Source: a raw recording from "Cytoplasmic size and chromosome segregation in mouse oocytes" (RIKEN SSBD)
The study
The authors artificially halve or double the cytoplasm of mouse oocytes, film controls alongside, and test whether cytoplasmic size affects the acentrosomal spindle and chromosome segregation in meiosis I.

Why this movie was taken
It is one of a collection of recordings made to compare meiosis I between oocytes of different cytoplasmic size. Whether this oocyte is halved, doubled or control was not recorded; the "L" in the file name is unexplained. It was not chosen for what it shows and may be uneventful. Left panel: confocal fluorescence, maximum projection of 11 planes 4 µm apart, so depth is lost. Green (EGFP) is probably spindle microtubules and magenta (mCherry) probably chromosomes; both are inferred. Right panel: transmitted light, middle plane only. The field is 53 µm (0.119 µm per pixel). There are 199 frames about 5.04 min apart, 0 to 998.4 min; the meiotic stage at time 0 is not recorded. 23 frames are missing and black. Whole-field jumps are probably the microscope re-centring. Images are smoothed (gamma 0.8) with fixed contrast per channel, so a weak channel may show mostly background; bleaching is uncorrected.

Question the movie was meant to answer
How do the spindle and chromosomes behave over time in an oocyte of a given cytoplasmic size, and does this differ between sizes?

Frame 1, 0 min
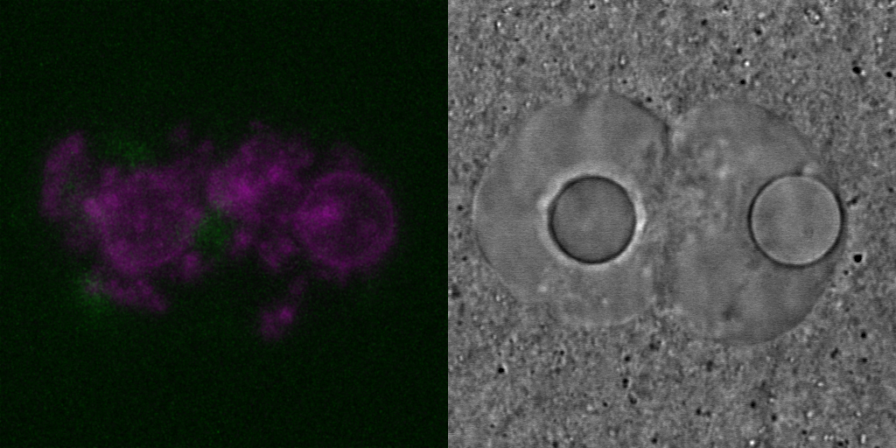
This oocyte is still in prophase I, before nuclear envelope breakdown. It holds two intact germinal vesicles, each roughly 23 µm across, pressed together within granular cytoplasm, and each has one large, smooth nucleolus. Two nuclei with no visible membrane between them suggest a fusion of two oocytes, and so probably a doubled cell, but the cell edge lies outside the field and its size cannot be checked.

The presumed chromosome marker forms clumps and strands in both nuclei and a rim around each nucleolus, most clearly in the right-hand one. Such rims are typical of fully grown oocytes that are competent to mature. There are no separate condensed bivalents. The presumed microtubule marker shows no spindle, only faint patches, one at the contact between the nuclei; these are probably microtubules around acentriolar organizing centres (MTOCs).

In mouse oocytes generally, rising CDK1 activity breaks down the envelope and chromosomes condense. Microtubules then grow from MTOCs and around chromatin, and sort into a bipolar spindle without centrosomes. Chromosomes align over hours, homologues separate, and a polar body is extruded. The experiment asks whether cytoplasmic volume alters this assembly and its fidelity. Here, two chromosome sets could also share one spindle or build two, which would complicate any size effect.

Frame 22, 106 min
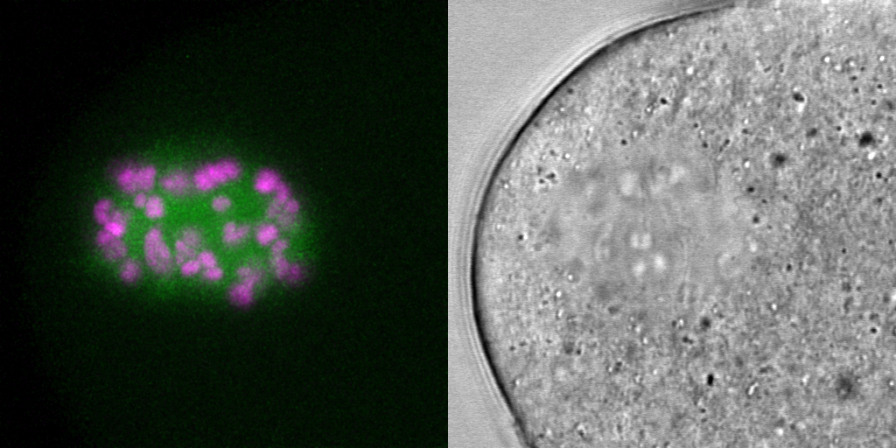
The oocyte has resumed meiosis and entered prometaphase, gathering the contents of both nuclei into one microtubule mass. At 20 min the microtubule marker lay in a band between the nuclei; by 35 min the partition between them had largely opened and chromatin had condensed into threads, with bright rims around both nucleoli. By 45 min both envelopes and both nucleoli were gone, as expected from rising CDK1 activity. Chromosomes from both nuclei then sat in one compact cluster about 20 µm across, and by 60–75 min microtubules projected from several sides.

By 106 min microtubules fill an ellipsoid about 26 µm long, with separate chromosomes over its surface and edges. In other mouse oocytes, expanding microtubules push chromosomes outward, and this fits. Two chromosome sets probably now share one structure, but overlap prevents a count. There are no focused poles or metaphase plate.

The cell's size stays open. Its visible edge fits a radius of about 40–45 µm at 45–81 min but only about 30 µm at 106 min, so the oocyte is not a simple sphere and this short arc cannot tell an ordinary cell from a doubled one.

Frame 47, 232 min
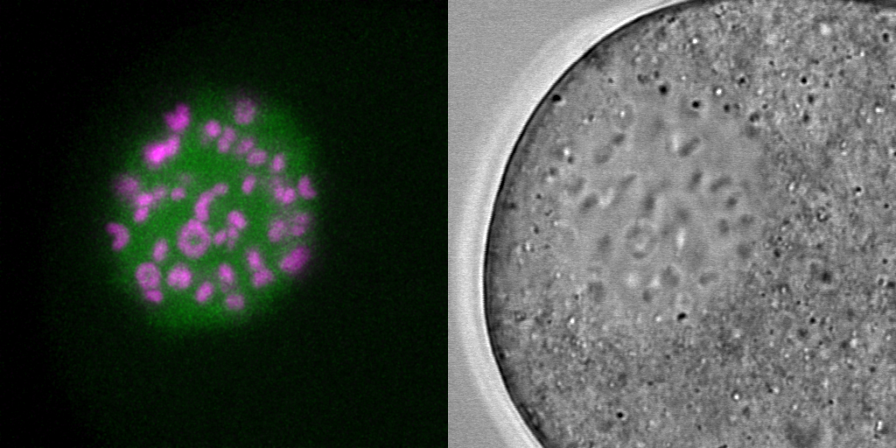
The oocyte is still in prometaphase, enlarging its spindle and spreading the chromosomes through it without aligning them. The microtubule mass was about 26 µm long at 106 min. It lengthened along a new axis to roughly 33 by 23 µm by 192 min, with chromosome-free microtubules at both ends, perhaps early bipolar sorting. By 232 min it is rounder, about 29 by 24 µm. It may have lost this polarity or tilted toward the viewer. In other mouse oocytes the microtubule mass makes several attempts before a stable bipolar spindle forms [PMC7253481], so a failed attempt is plausible.

Chromosomes were mostly peripheral until about 146 min, and now many lie across the granule-poor spindle region even in the transmitted-light middle plane. They still spread over about 25 µm. Some have probably moved inward as kinetochores gain and correct attachments. One closed ring, traceable since about 141 min, is probably a bivalent whose homologues remain joined by crossovers.

Roughly 35–40 bodies are distinguishable. Although some may be lobes of one bivalent, this exceeds the normal 20 and supports two chromosome sets sharing one spindle, strengthening the fusion interpretation.

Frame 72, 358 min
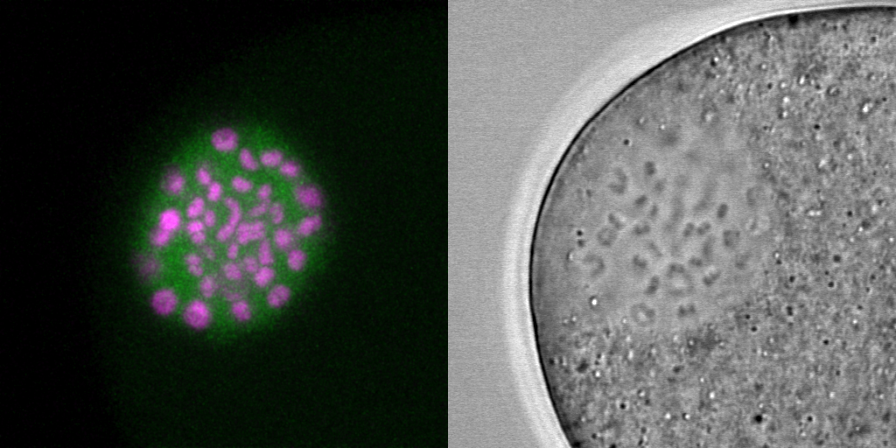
The oocyte shows no homologue separation; it is holding its chromosomes in a spindle that has become more compact and is gradually drawing them together, perhaps towards a plate viewed partly along the spindle axis. The microtubule mass shrank from about 29 by 24 to roughly 25 by 22 µm, and the chromosome spread from about 25 by 24 to 23 by 19 µm. Chromosomes now occupy the spindle interior more evenly. Many, including ring-shaped ones, are sharp together in the single transmitted-light plane, as a face-on plate would produce. At 318 min they formed a denser oblique band, probably because the spindle rocked, then looked more open again by 338 min. A late prometaphase spindle with chromosomes at several depths remains possible.

About 40 bodies are now distinguishable, close to two sets of 20 bivalents, which further supports fusion. Probably kinetochores are still stabilizing attachments while the spindle checkpoint restrains anaphase; neither is visible here.

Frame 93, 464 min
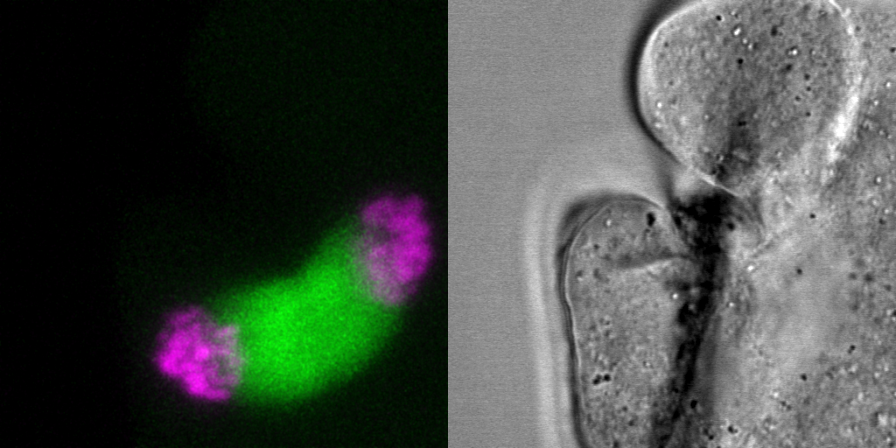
The oocyte has passed through anaphase I, separating its chromosomes into two groups, and is now attempting polar body extrusion. Between about 413 and 429 min the spindle turned side-on, showing stretched bivalents aligned lengthwise across the middle of one bipolar spindle about 30 by 20 µm. The plate was about 17 µm wide, narrower than the 19–23 µm chromosome spread at 358 min, so the chromosomes gathered while the spindle narrowed and lengthened; turning alone does not explain the change.

Separation was abrupt: homologues were still together at 439 min, and the groups were about 17 µm apart by 444 min and 27 µm by 464 min. No laggard is visible, but overlap prevents counting. In mouse oocytes, APC/C activates separase, which cleaves arm cohesin.

Microtubules left the poles and concentrated into a bright, curved central spindle, probably by antiparallel bundling. The spindle lay along the cortex. In other mouse eggs, chromosomes make the cortex above them protrude while the spindle midzone induces a one-sided furrow [PMC3179692]; the two bulges and intervening furrow at 444 min fit this. Now one group appears inside the lower protrusion and the other in the main cytoplasm; the larger upper lobe contains no obvious chromosomes. Separation of the polar body is not yet evident.

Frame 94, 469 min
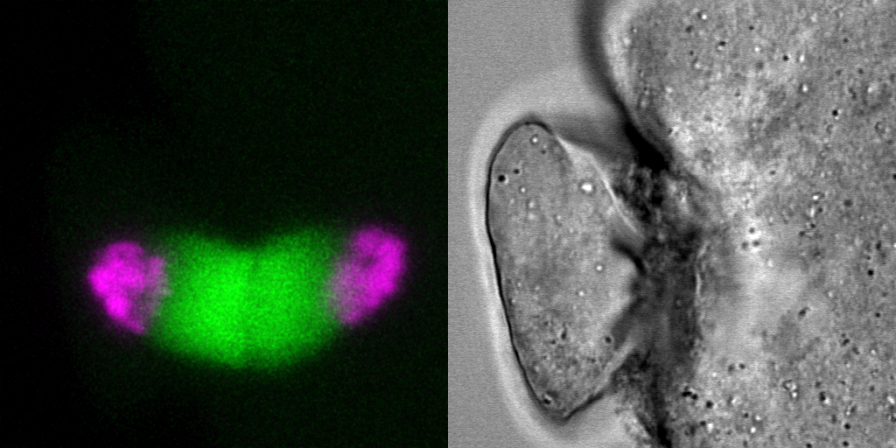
The oocyte is resolving its two-bulge shape into one polar body while the central spindle straightens and swings perpendicular to the division cleft. Its axis has turned by nearly 30° since 464 min, carrying one chromosome group outward and leaving the other in the oocyte; in other mouse eggs such rotation depends on the protruding actomyosin cap and the furrow over the midzone [PMC3179692]. The chromosome-free upper lobe no longer stands apart: its cytoplasm now looks continuous with the oocyte, so the cortex there has probably relaxed, although rotation could have moved its boundary out of the single transmitted-light plane. The lower protrusion is now a distinct compartment, roughly 36 by 18 µm in section, with creased membrane at its base.

The groups moved only slightly, from about 27 to 29 µm apart, so most segregation is over. A faint dark line now crosses the microtubules midway, beside a shallow notch. In other dividing cells, such a line marks dense antiparallel overlap that excludes label; here it probably does too, with the furrow ingressing there. The bundle is still about 15 µm wide, so cytokinesis is incomplete.

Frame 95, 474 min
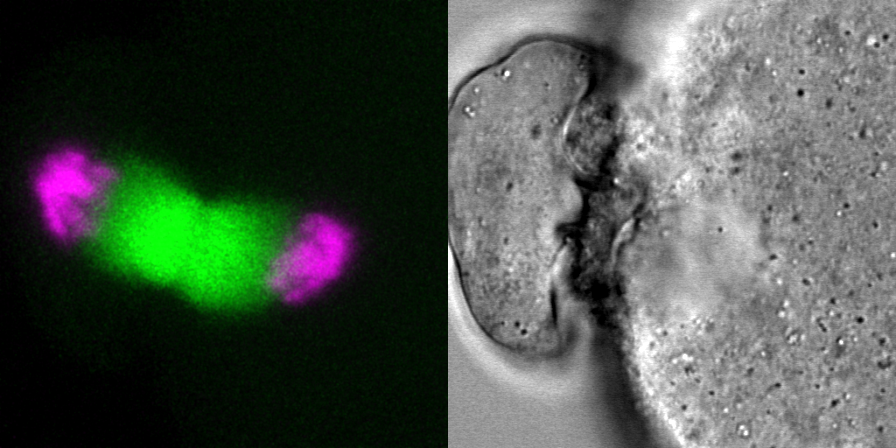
The oocyte is now constricting the central spindle, as expected when the polar body furrow tightens around it. At 469 min the microtubule bundle was about 15 µm wide with a shallow notch on one side. It is now pinched on both sides to roughly 11 µm, and the waist lies in the dark, folded region between the protrusion and the oocyte. An actomyosin ring is probably drawing in the cortex, although neither actin nor myosin is labelled.

The chromosome groups are about 30 µm apart, little changed, so segregation has essentially stopped while cytokinesis continues. One group lies within the prospective polar body and the other beside a granule-poor, spindle-containing zone of oocyte cytoplasm. The protrusion's inner membrane is more sharply defined, with a deeper cleft at one end.

The dark midline is less evident, but the midzone signal now reaches the top of the recorded range and would hide it, so this says nothing against dense overlap there. The thick microtubule bridge shows that abscission is not complete.

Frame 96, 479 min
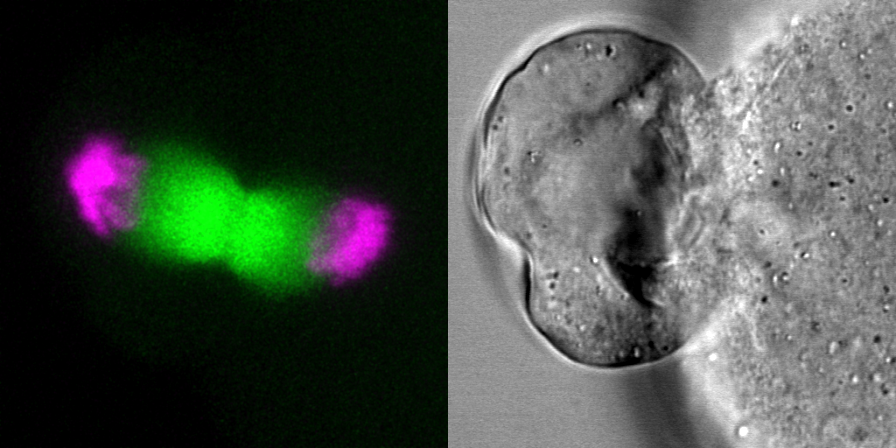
The oocyte is still constricting the central spindle: both furrow notches have deepened, and the waist has narrowed from roughly 10–11 to 9 µm. A faint dimmer band crosses it again, which fits antiparallel overlap that excludes label, although a thinner bundle would also look dimmer there. The chromosome groups are about 30–31 µm apart, a difference too small to count as renewed anaphase movement.

The prospective polar body has changed more than the spindle. It is rounder, about 40 by 25 µm in section, and an outer indentation divides it into a large lobe and a small one. Its cortex is probably remodelling unevenly under actomyosin tension, perhaps as furrowing moves cytoplasm, but rotation through the single transmitted-light plane could give the same shape. The inner membrane that was sharp at 474 min is now obscured by folds, so it did not mark a completed boundary. The waist still lies at the protrusion's base, and its thick bridge shows cytokinesis is incomplete.

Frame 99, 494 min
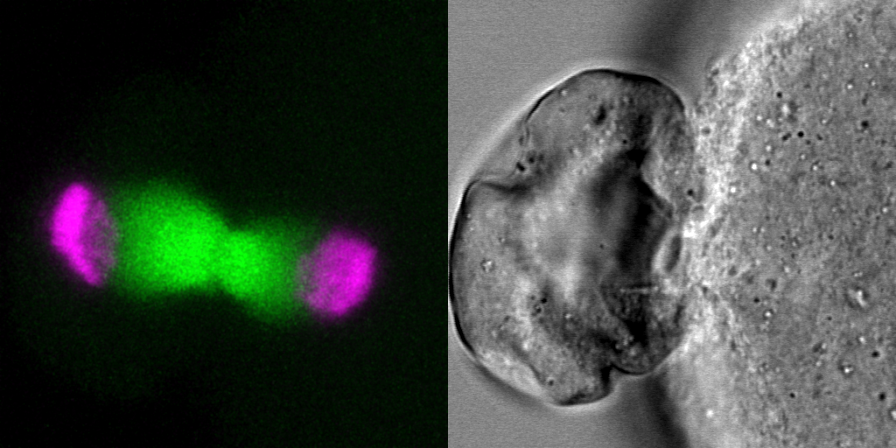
The oocyte continues cytokinesis steadily: the waist of the central spindle has narrowed from about 9 to 7 µm in 15 minutes, about half of it by 484 min. Ring contraction is probably now working against the dense microtubule bundle. The thick bridge rules out abscission, although the polar body looks more clearly set apart from the oocyte on either side of it.

The chromosome groups remain about 31 µm apart. The polar-body group has flattened from a lumpy cluster of about 11 by 9 µm to a smoother, curved plate of about 12 by 7 µm, with a fainter spindle-facing side. In anaphase generally, centromeres lead and arms trail, so that side may be arms being drawn in; the plate could equally be turning edge-on. There is no sign of nuclear re-formation, and mouse oocytes normally go directly into meiosis II.

The polar-body indentation I described shifted and sharpened by 484 min, and by 494 min creases lie at other places. The cortex is therefore probably still deforming under uneven tension, or turning through the focal plane, so those lobes were not lasting subdivisions.

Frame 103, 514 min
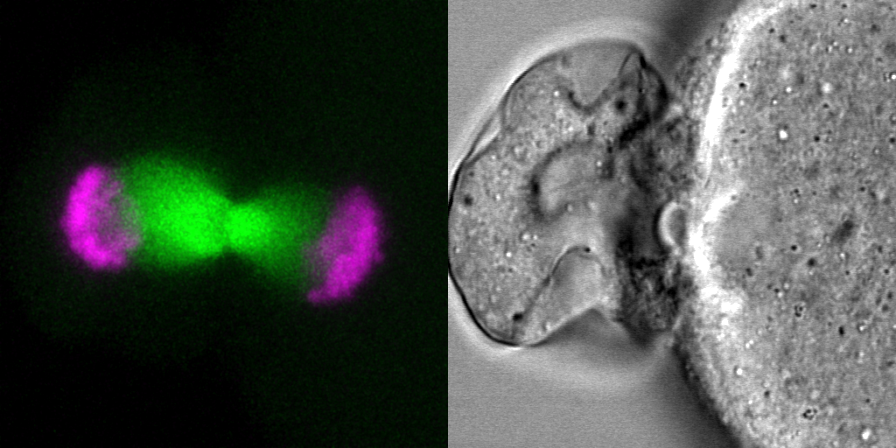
The oocyte has tightened the polar body furrow a little further, but thick microtubules still join the two sides. The waist narrowed from about 7 to 5–6 µm, mostly by 509 min, and did not change in the last five minutes. The compacted central spindle may be resisting the actomyosin ring. The dim midline across the waist became clearer at 509 and 514 min; its repeated return supports antiparallel overlap that excludes label. A small oval profile in transmitted light coincides with the waist and may be the neck or forming midbody ring.

Microtubules are brightest beside this waist and fade toward the chromosomes, especially on the oocyte side. The groups remain about 30 µm apart. The oocyte group has gone from compact to an oblique plate about 14 µm long, probably turning edge-on, although spreading is possible. Neither group clearly compacts.

The polar body cortex keeps folding while the oocyte edge looks smoother and rounder. Abscission is not visible.

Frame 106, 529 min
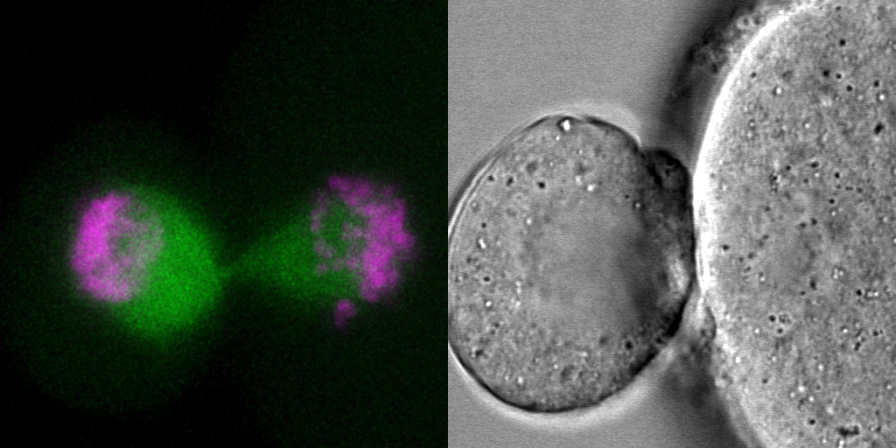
The oocyte has nearly closed the polar body neck: the microtubule waist narrowed steadily from 5–6 to roughly 2–3 µm. A thin microtubule thread still seems to link the two sides, so abscission is not shown.

The polar body cortex was deeply indented at 519 min, then relaxed into a smooth, rounded cell about 35 by 28 µm by 529 min. Falling, more uniform actomyosin tension probably explains this, although rotation could contribute. Its granule-poor interior matches the retained microtubule mass.

The microtubule marker has dimmed sharply, most of all at the waist, while faint haze fills the polar body. This suggests central-spindle disassembly releasing tubulin. The chromosome groups remain about 30 µm apart. The oocyte's group is coming apart: its plate turned ragged by 524 min and now shows separate bodies around a gap, with one small body lying apart, so the chromosomes are probably loosening ahead of meiosis II. The polar-body group also looks more open but stays in one piece, which tilt could explain. No meiosis II spindle is recognizable yet.

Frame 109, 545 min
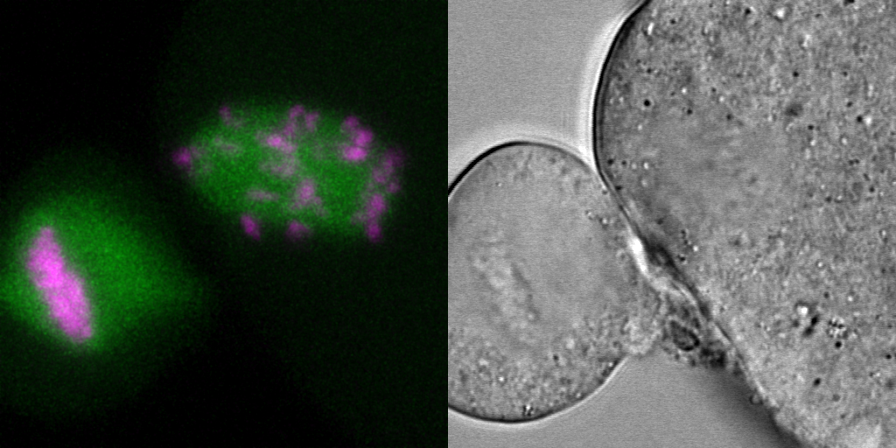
The oocyte has gone straight into meiosis II, building a new spindle while the last midzone microtubules disappear. The thread to the polar body was still faintly present at 534 and 540 min and is no longer visible at 545 min. This fits late cytokinesis, but a membrane bridge could persist, so abscission is not proven.

The oocyte's microtubules first faded to a weak cone, then reassembled around the chromosomes into an ellipsoid about 26 by 16 µm. The chromosomes separated into individual bodies, many at its edges, as in prometaphase I. Chromatin-derived Ran-GTP and MTOCs probably drive this as CDK1 activity rises again. The small outlying body stays at the spindle's edge.

The polar body's chromosomes instead remain a dense plate, about 15 by 4 µm and now edge-on, in diffuse, fading microtubules. The sisters therefore already behave differently, probably because of unequal cytoplasm or regulators.

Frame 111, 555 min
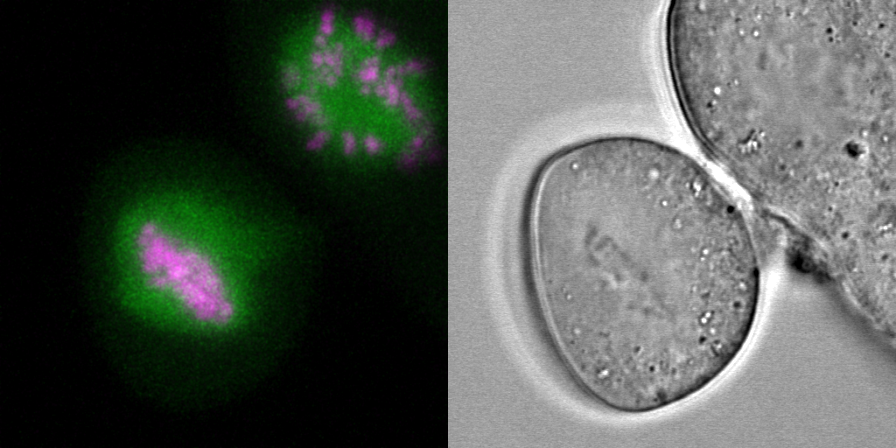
The oocyte is still in an early, prometaphase-like stage of meiosis II. Its chromosomes remain as separate bodies over the spindle and around its edge, with no plate. The spindle looks rounder, about 19 by 18 µm instead of 26 by 16, but it now touches the field edge, so tilt or cropping could explain this rather than shortening.

The polar body is losing its midzone polarity. The microtubule signal, earlier a cone tapering toward the neck, has become a broader haze on both sides of the chromosomes. Residual bundles are probably still depolymerizing, while some microtubules may be regrowing around chromatin; no spindle is defined.

The polar body's plate widened from about 4 to 7 µm, then narrowed to 5–6 µm, so much of this is probably turning. Its lumpier outline and the short, dark profiles in transmitted light suggest packed but still condensed chromosomes, with no nucleus forming. The contrast with the oocyte is therefore real but less sharp than the dense plate at 545 min implied.

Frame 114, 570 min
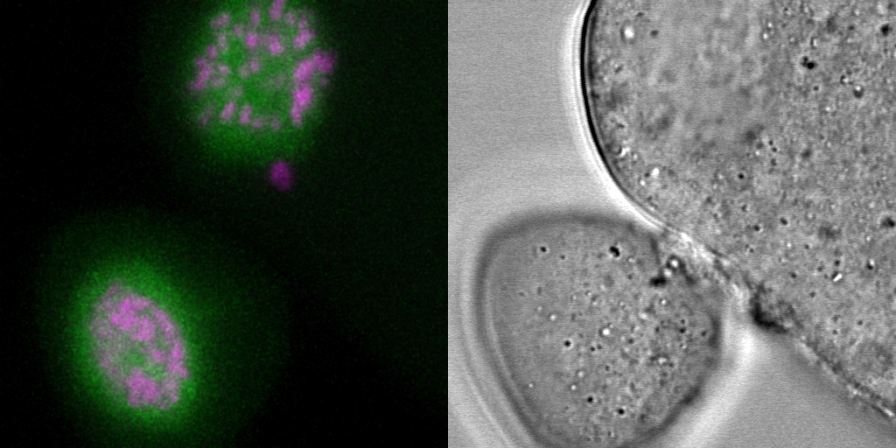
The polar body's chromosome plate is probably turning face-on, while the oocyte remains in prometaphase-like meiosis II. In the polar body, the packed plate widened from about 5 to 10–11 µm at a nearly constant 15 µm length, inside a more even microtubule haze. Because its width already went up and down between 545 and 560 min, rotation explains this opening better than swelling. Dense patches, joined by fainter signal, remain inside the oval, so the chromosomes are probably still condensed. No envelope or nucleolus is visible, and nothing shows a nucleus forming, although slight decondensation cannot be excluded in a projection.

The oocyte's chromosomes remain short and distinct, spread over a rounded spindle without a clear plate. One body emerged beyond the edge by 565 min and now lies about 5 µm away, with no obvious microtubules around it. It may be the earlier outlier, unattached or drifting, though rotation could exaggerate the gap. If it stays isolated, aneuploidy becomes a risk.

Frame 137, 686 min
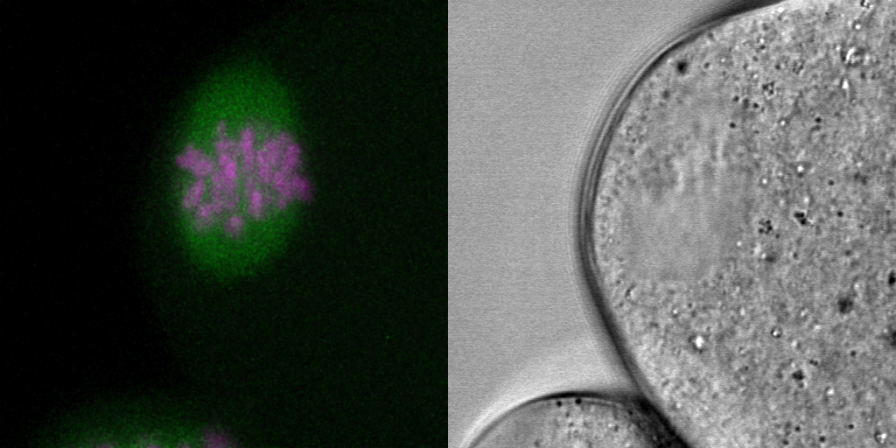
The oocyte has given its meiosis II spindle two clear ends and is gathering chromosomes toward its middle. By 645 min chromosome-poor microtubules showed at one end, and by 676–686 min at both. The spindle is about 25 by 16 µm and lies beneath and parallel to the cortex. The chromosome band looks 12–13 µm deep; either alignment is still loose or the spindle is tilted enough to make it look so. The stray body was still about 5 µm out at 575 min, but by 585 min a body touched the chromosome mass in its place, and none is separate at 625 min, when nearly the whole spindle is visible. It was probably recaptured, though turning could also have brought it into line.

The polar body kept its chromosomes condensed. They opened from a 13 µm disc at 590 min into separate clumps scattered over about 20 µm by 645–666 min, with microtubules among them. Chromatin-driven microtubule growth is probably pushing them apart, as in prometaphase, but without visible bipolarity. It has since mostly left the field.

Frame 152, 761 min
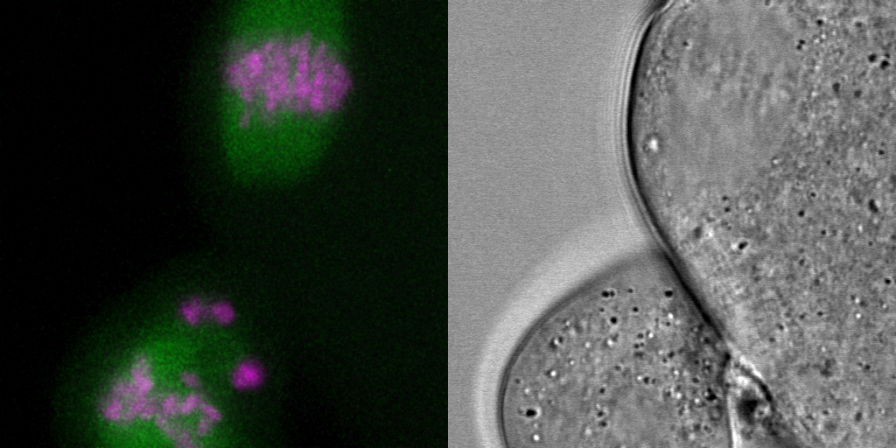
The oocyte is holding a bipolar meiosis II spindle with its chromosomes in a central plate, consistent with metaphase II. At 726–736 min the chromosomes spread over a disc about 13–14 µm wide and 12 µm deep. By 741–756 min they formed a band roughly 7.5–9 µm deep, and the spindle lengthened from about 24 to 27 µm. A tilt of about 30° coming upright would give both changes, so the plate had probably formed already and mostly turned side-on, with some tightening possible. A few chromosomes still project from the band, and no sister separation is visible. Mouse eggs normally wait here because Emi2 restrains APC/C.

The polar body's chromosomes remain disorganized. An irregular cluster lies among microtubules, while a two-lobed body and a round body sit nearer its edge, beyond the strongest microtubule signal. They are smooth and bright, so probably clumped chromosomes that failed to join the main mass. Early degeneration or micronucleus formation is possible, but no envelope is visible.

